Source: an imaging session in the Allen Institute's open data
# Layer 6 feedback neurons hold steady through fast motion and ring after slow motion

When a bold pattern of stripes drifted slowly across a screen and then vanished, the deep visual cortex of this mouse often did not simply go quiet. The pooled activity of the neurons that feed back to the thalamus plunged, rebounded, plunged and rebounded again, about 3.6 times a second. The same stripes drifting quickly drove the cell bodies harder, yet left no ringing at all.

The split between slow and fast motion ran through the whole recording. Slow gratings produced responses that sagged, but that reached the dendrites high above the cell bodies. Fast gratings produced sustained responses that those dendrites largely failed to share. The endings of slow and fast gratings even excited different small sets of cells. All of this comes from one hour in one mouse, which ran almost without stopping.

## The cells and the experiment

Visual signals reach the primary visual cortex through the thalamus, and corticothalamic neurons in layer 6 send a projection back. Other work shows that they excite thalamic relay cells directly and inhibit them indirectly, through the thalamic reticular nucleus and local interneurons. In awake mice watching movies their feedback raises thalamic gain and shifts relay cells from bursts towards steady firing, though its effects during gratings are mixed (Spacek et al., 2022, eLife). Under anaesthesia they fire very sparsely and are sharply tuned to orientation (Vélez-Fort et al., 2014, Neuron).

Here the Ntsr1-Cre line, which marks these neurons, supplied them with the calcium indicator jGCaMP8s. A two-photon microscope imaged six planes of primary visual cortex, each 14 times a second, in an eight-month-old male. Three deep planes held 258 cell bodies. Three upper planes, at 51 to 101 µm, held 120 small segments of fine processes, most likely apical dendrites. The deep planes were logged at 330 to 430 µm, which is unusually shallow for layer 6, so the cells' identity rests on the genetic label. The neuropil, the mesh of labelled dendrites and axons between cell bodies, gave a pooled signal from the same class.

The mouse had no task. It saw two-second drifting gratings in eight directions, separated by one second of grey. Two blocks varied contrast from 5% to 80% at a drift rate of 1 Hz, meaning one stripe cycle per second. Two others varied the rate from 1 to 15 Hz at 80% contrast. The 1,120 trials included 28 blanks, and six minutes of grey screen divided the hour. The logged stimulus times were one second late, so timings here follow the screen's light sensor.

Gratings excited 223 of the cell bodies, called driven cells below, and on average suppressed another 31. Response sizes are percentage changes in fluorescence. Shading in the figures marks the gratings.

## 1. The circuit rings when a strong, slow grating ends

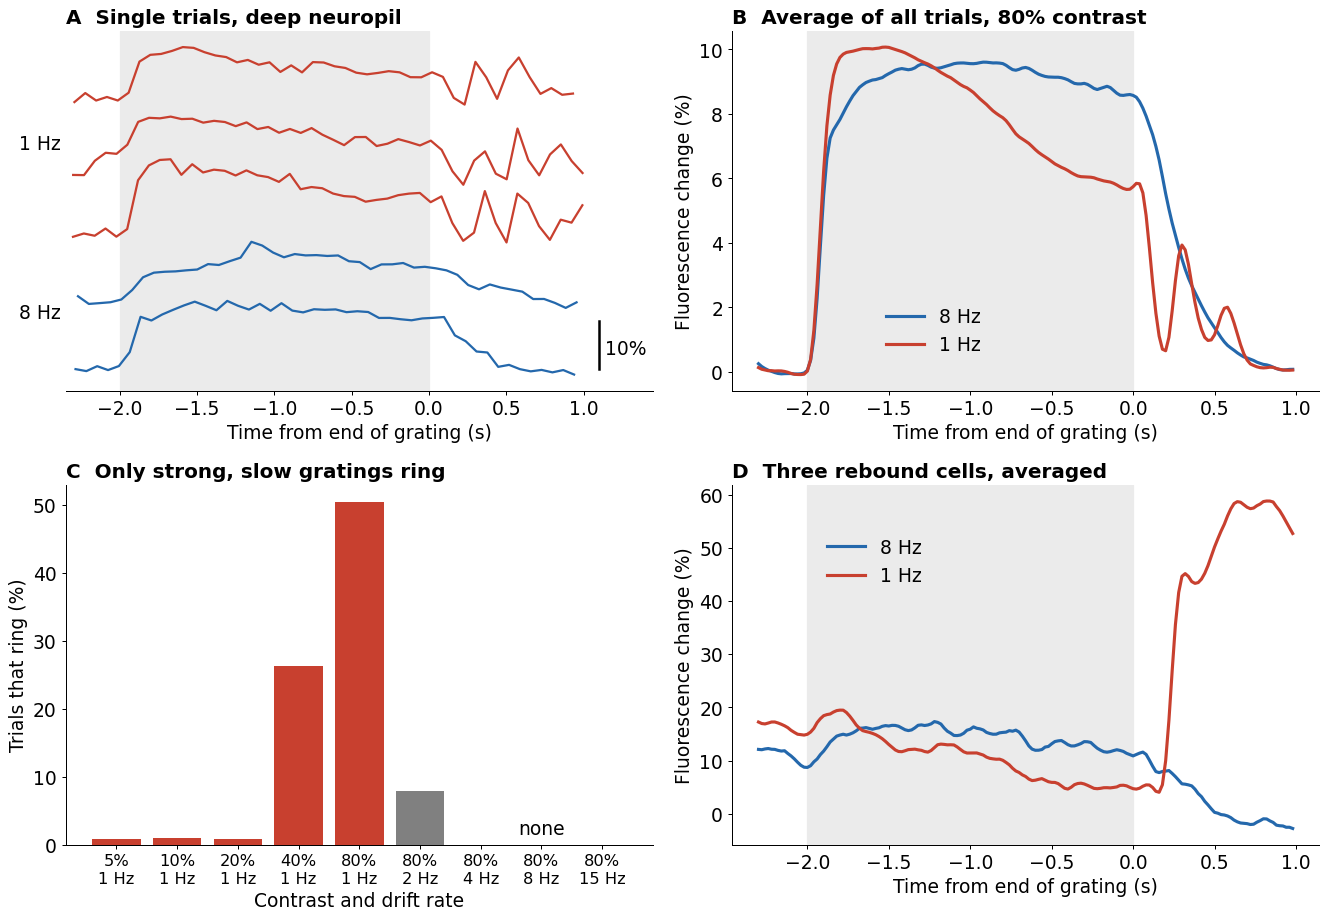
After an 80% contrast, 1 Hz grating, the deep neuropil fell to a trough at 0.19 seconds, then peaked at 0.29 and 0.57 seconds. The rhythm was plain on single trials (panel A shows strong examples). It appeared with the same timing in all six planes, though far more weakly in the upper ones.

A trial counts as ringing if the rhythm exceeded that in 99% of comparable stretches of grey screen. Half of the strong, slow gratings did so, 108 of 214, with no dependence on direction; a stricter demand for a sustained rhythm leaves 30 to 40%. At 40% contrast 26% of trials rang, and at 20% or below the share was at chance, 3 of 327. Drift rate mattered just as sharply: 8% of trials rang at 2 Hz, and none of 336 at 4 Hz or faster. The rhythm waited for the stimulus to end, appearing in the last second of the strong, slow grating only once.

A running mouse's stride could shake the brain at a similar frequency, and this mouse did tend to brake on ringing trials, by 3.7 cm/s against 0.3 on the others. Movement is nevertheless a poor explanation. The rhythm kept time with the end of the grating and had no relation beyond chance to the rhythm of the wheel. It occurred on 21 trials with no slowing, while only 1 of 183 hard brakes after faint or fast gratings produced it.

How many cell bodies take part is less certain. The rhythm was detectable in 138 with the usual allowance for light from the surrounding neuropil, but in only 25 with a severe allowance. It is most securely a property of the pooled dendrites and axons.

Visually evoked rhythms of 3 to 5 Hz are known in mouse visual cortex (Einstein et al., 2017, Journal of Neuroscience) and have been tied to the loop with the thalamus (Nestvogel and McCormick, 2022, Neuron). The probable mechanism is that an abrupt loss of drive leaves relay cells inhibited, they rebound in a burst, and the burst recruits the next round of inhibition. The thalamus was not recorded here, and a cortical origin remains possible.

Two details stand out. Running did not prevent the rhythm: the mouse's median speed during ringing was 17 cm/s. And although familiarity can promote such rhythms (Gao et al., 2021, Journal of Neuroscience), this one faded with repetition, following 81%, 51%, 48% and 23% of strong, slow gratings in the four successive blocks. The decline tracked elapsed time more closely than the mouse's rising speed, but habituation cannot be separated from a slow change in arousal.

## 2. Cell bodies favour fast drift, and slow responses sag

Neurons in mouse primary visual cortex typically prefer drift rates near 3 Hz or lower (measured under anaesthesia by Camillo et al., 2020, Frontiers in Neuroscience). Here 115 of the 223 driven cells, or 52%, responded best at 8 or 15 Hz, and only 17% at 1 Hz. Averaged over all directions, their response rose from 14% at 1 Hz to 22% at 8 Hz, and was still 21% at 15 Hz. The preference was stable: 95% of cells chose the same or a neighbouring rate in the two halves of the session. It hardly changed with the allowance for neuropil.

Much of the advantage developed during the stimulus. The neuropil initially responded at least as strongly to 1 Hz as to 8 Hz (panel B above). By the last half second it retained only 60% of its early response to the slow grating, against 98% for the fast one. Among driven cell bodies, 87% sustained the fast response better. Their gap widened from both sides: the average response slipped from 15% to 12% during the slow grating, and grew from 19% to 24% during the fast one.

The sag depended on contrast too. At 10% contrast the neuropil kept 95% of its response to a slow grating, and at 5% the response grew. A plausible cause is adaptation or inhibition that accumulates while a bold stripe lingers over each part of the retina. The stimulus that sagged most also rang most, but sag alone was not enough. At 20% contrast the response fell to about 70% without ringing, and the size of the sag on a given trial did not predict the ringing that followed.

## 3. The upper dendrites favour slow drift

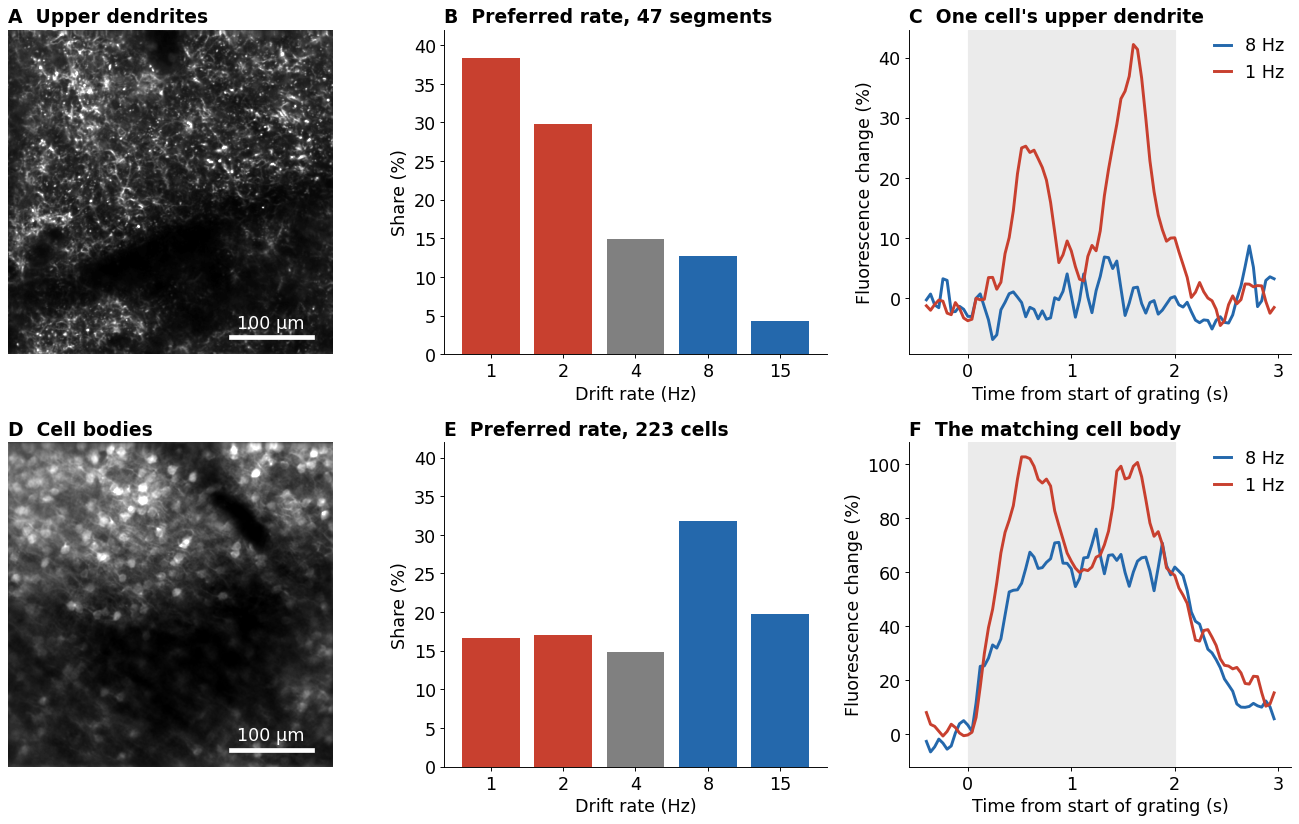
The upper planes showed the opposite preference. Of 47 segments driven by gratings, 68% preferred 1 or 2 Hz and only 17% preferred 8 or 15 Hz. Their responses were small, typically about 7% to the best grating. The upper neuropil even changed sign, brightening by 0.7% at the start of a slow grating and dimming by 0.2% at the start of an 8 Hz one. These changes are slight, but the deep neuropil responded almost equally to both at that moment, so signal leaking between planes cannot easily explain them.

The upper processes might simply belong to different neurons. Weakly responding cell bodies also favoured fast drift less often, at 32%, so weak signals may contribute. But nine cell bodies could be paired with an upper segment that shared their moment-to-moment fluctuations. In each pair the segment lay about 135 µm to the same side of the cell body, a placement met by only 1% of arbitrary pairs. That is the arrangement expected of parallel apical dendrites rising at a slant through the imaged planes.

In the clearest pair (panels C and F), the cell body responded by 76% to its preferred direction at 1 Hz and by 59% at 8 Hz. Its presumed dendrite responded by 16% at 1 Hz, pulsing once per stripe, and not at all at 8 Hz. Six paired cells were often strongly active during both slow and fast gratings. On those trials the cell body's signal was about equal at fast and slow rates, with a median ratio of 1.1. The dendrite's signal was smaller at fast rates in all six, with a median ratio of 0.42. The other three pairs offered few such trials, and one went the opposite way.

Two mechanisms could do this. Slow stripes may bunch spikes into bursts that invade the distant dendrite, whereas the steadier firing caused by fast stripes does not. Alternatively, fast gratings may recruit inhibition aimed at the upper dendrites. The dimming of the upper neuropil favours inhibition, as does the finding that the difference persisted in four of the six cells after allowing for the peak of the cell body's response. Imaging at this rate cannot resolve bursts, so both remain guesses.

## 4. Driven cells are selective, reliable and very sensitive

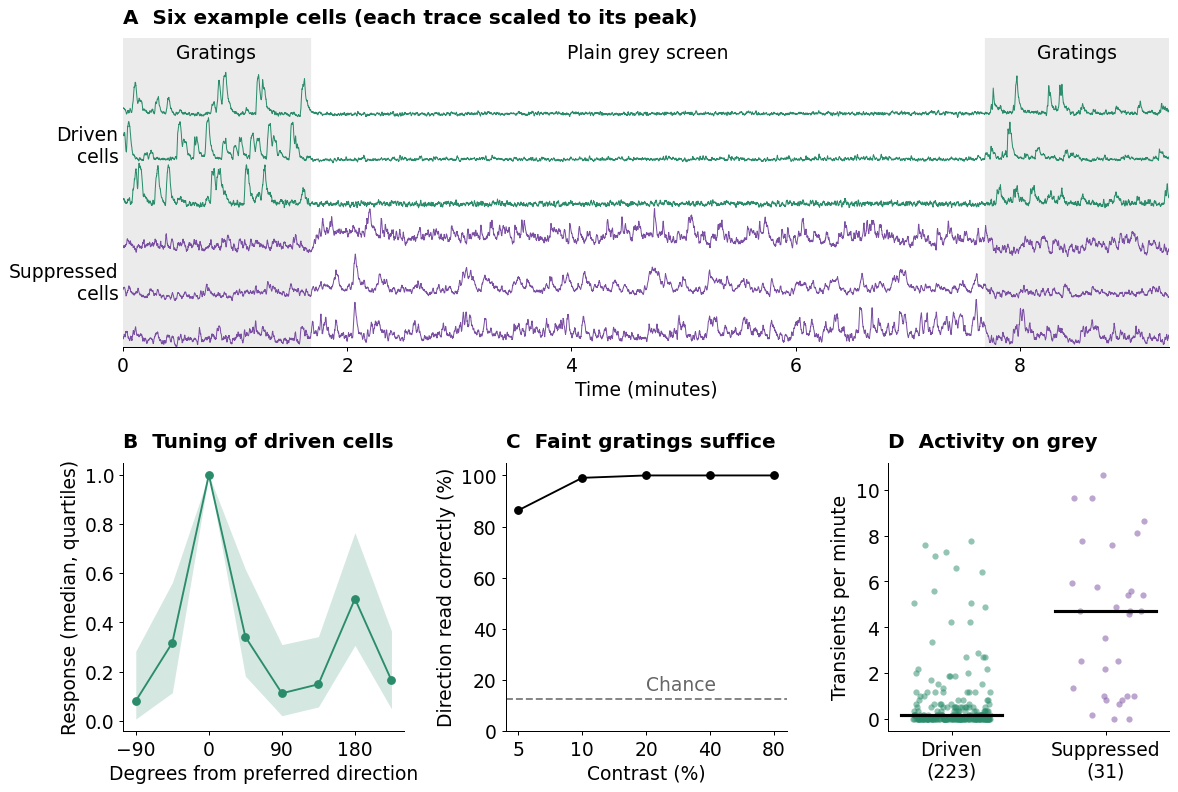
The driven cells made up 86% of the population, more than the reputation of this class for sparse firing might suggest, although cells that never lit up may have gone uncounted. A typical cell brightened by 52% to its best grating and by about a tenth of that to the perpendicular orientation. Thirty percent responded at least three times as strongly to one direction as to its opposite. Neighbouring cells had unrelated preferences.

Knowing the stimulus predicted a median 63% of a cell's variation from trial to trial in the other half of the session. The population identified which of eight directions was shown on 86% of held-out trials at just 5% contrast, on 99% at 10%, and on every trial above that. Faint stimuli cost time more than accuracy: the neuropil reached half its peak in 0.10 seconds at 80% contrast and in 0.42 seconds at 5%.

The sharp tuning probably arrives with the cells' synaptic input, as intracellular recordings have shown (Vélez-Fort et al., 2014). The thalamus can therefore receive a specific report of orientation and direction even when the pattern is very faint.

## 5. A different set of cells is active when the screen is empty

During the six minutes of grey, half of the driven cells produced no detectable calcium transient, although the mouse kept running. Their median rate was 0.17 per minute. The 31 suppressed cells produced a median of 4.7 per minute. This 12% of the population supplied 47% of all transients on the grey screen. Some such difference is expected, since suppression shows only in a cell that has activity to lose.

Their suppression deepened with contrast, from 6% late in the faintest slow grating to 21% in the strongest. Subtracting neuropil can exaggerate such dips, but 22 of the 31 also dimmed without any subtraction, about a dozen of them reliably. Suppressed cells were commonest at the top of the labelled layer, making up 7 of 19 cells there against 24 of 239 deeper down. The division was not absolute. Thirteen suppressed cells were excited by some particular grating, and 21 driven cells produced at least two transients a minute on grey.

Activity on grey bore little resemblance to evoked activity. During gratings, driven cells with similar tuning also fluctuated together from trial to trial, with a correlation of 0.40 between the two kinds of similarity. On grey that relation fell to 0.04, partly because so many cells were silent.

The likely arrangement is that the suppressed cells have a standing source of excitation, which broadly tuned inhibition overrides when a pattern appears. Feedback to the thalamus would then continue in an empty scene, carried by different neurons. Whether they form a distinct subtype is unknown.

## 6. A few cells respond to endings, or to faint patterns

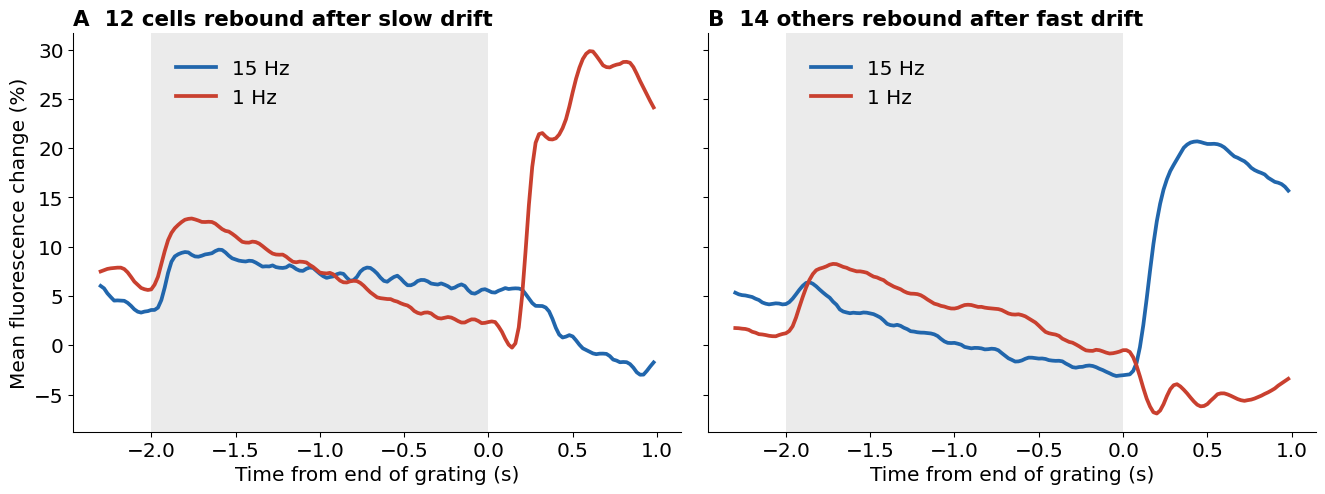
Twelve cell bodies became markedly more active after a strong, slow grating disappeared (panel A). The three shown in panel D of the first figure rose in steps that matched the peaks of the ringing. The most striking of them brightened by 70% after the grating, more than twice its best response during any grating. It did so after all eight directions, and showed no rebound after drift at 4 Hz or faster. Its rebound was nearly as large on trials without sustained ringing, so the first dip and recovery seem to suffice.

Fast motion had its own rebound cells. Fourteen brightened after a 15 Hz grating ended, in one smooth rise (panel B). The strongest climbed by 86% from its suppressed level, again after all eight directions, but by only 4% after a 1 Hz grating. No cell belonged to both sets, and eight of each remained without any neuropil subtraction. Which cells marked an ending therefore depended on how fast the vanished pattern had moved. The strongest cells' indifference to direction suggests release from inhibition, perhaps from separate sources for slow and fast motion, more than a response to an oriented afterimage.

Seventeen cells, 7% of the population, responded more to faint gratings than to strong ones in both halves of the session. Shuffling the contrasts yielded at most one such cell. In their preferred direction they averaged 19% at 10% contrast and only 1% at 80%. Subtracting neuropil steepens this fall. Without it, the strong grating still evoked over a third of the faint one's response, and fewer than half of the cells were individually convincing. Seven of the seventeen belonged to the suppressed group.

Preference for low contrast is known to be commoner in layer 2/3 than in deeper layers, and somatostatin interneurons are known to favour high contrast (Millman et al., 2020, eLife). These layer 6 cells may receive sensitive, tuned excitation that is overtaken by such inhibition as contrast rises.

## 7. Running speed adds little in a mouse that is already running

The mouse ran for 99% of the session and covered about 920 metres. Its median speed climbed from 19 cm/s in the first block to 33 cm/s in the last. Speed explained a median of only 0.5% of the variation in a driven cell's response that the stimulus left unexplained. Small effects were common but opposed, with 46 driven cells increasing with speed and 52 decreasing. Suppressed cells were more consistent: 14 increased and one decreased.

The gratings themselves altered the running. The mouse slowed by 2 to 3 cm/s during 8 and 15 Hz drift and sped up by 3 to 5 cm/s when it ended, the reverse of its braking after slow drift. Allowing for speed left intact the preference for fast drift, the dimming of the upper neuropil and the rebounds after fast gratings.

The effect of locomotion on these cells may already have been near its ceiling, and constant running may help explain their sensitivity and their taste for fast motion. With almost no rest and no pupil measurement, this session cannot test that.

## What this suggests about the feedback

In this mouse, the drift rate of a pattern changed how long layer 6 neurons sustained their response, how much of it appeared in their upper dendrites, and how the circuit returned to rest. One guess links these observations. Fast motion may hold the loop between cortex and thalamus in a steady state from which it relaxes without oscillating, while a few cells rebound once. Strong, slow motion may load the loop with adaptation and inhibition, so that removing the stimulus tips it briefly into oscillation. If so, thalamic relay cells should burst about 0.3 and 0.6 seconds after a strong 1 Hz grating ends, and should show no such rhythm after an 8 Hz one.

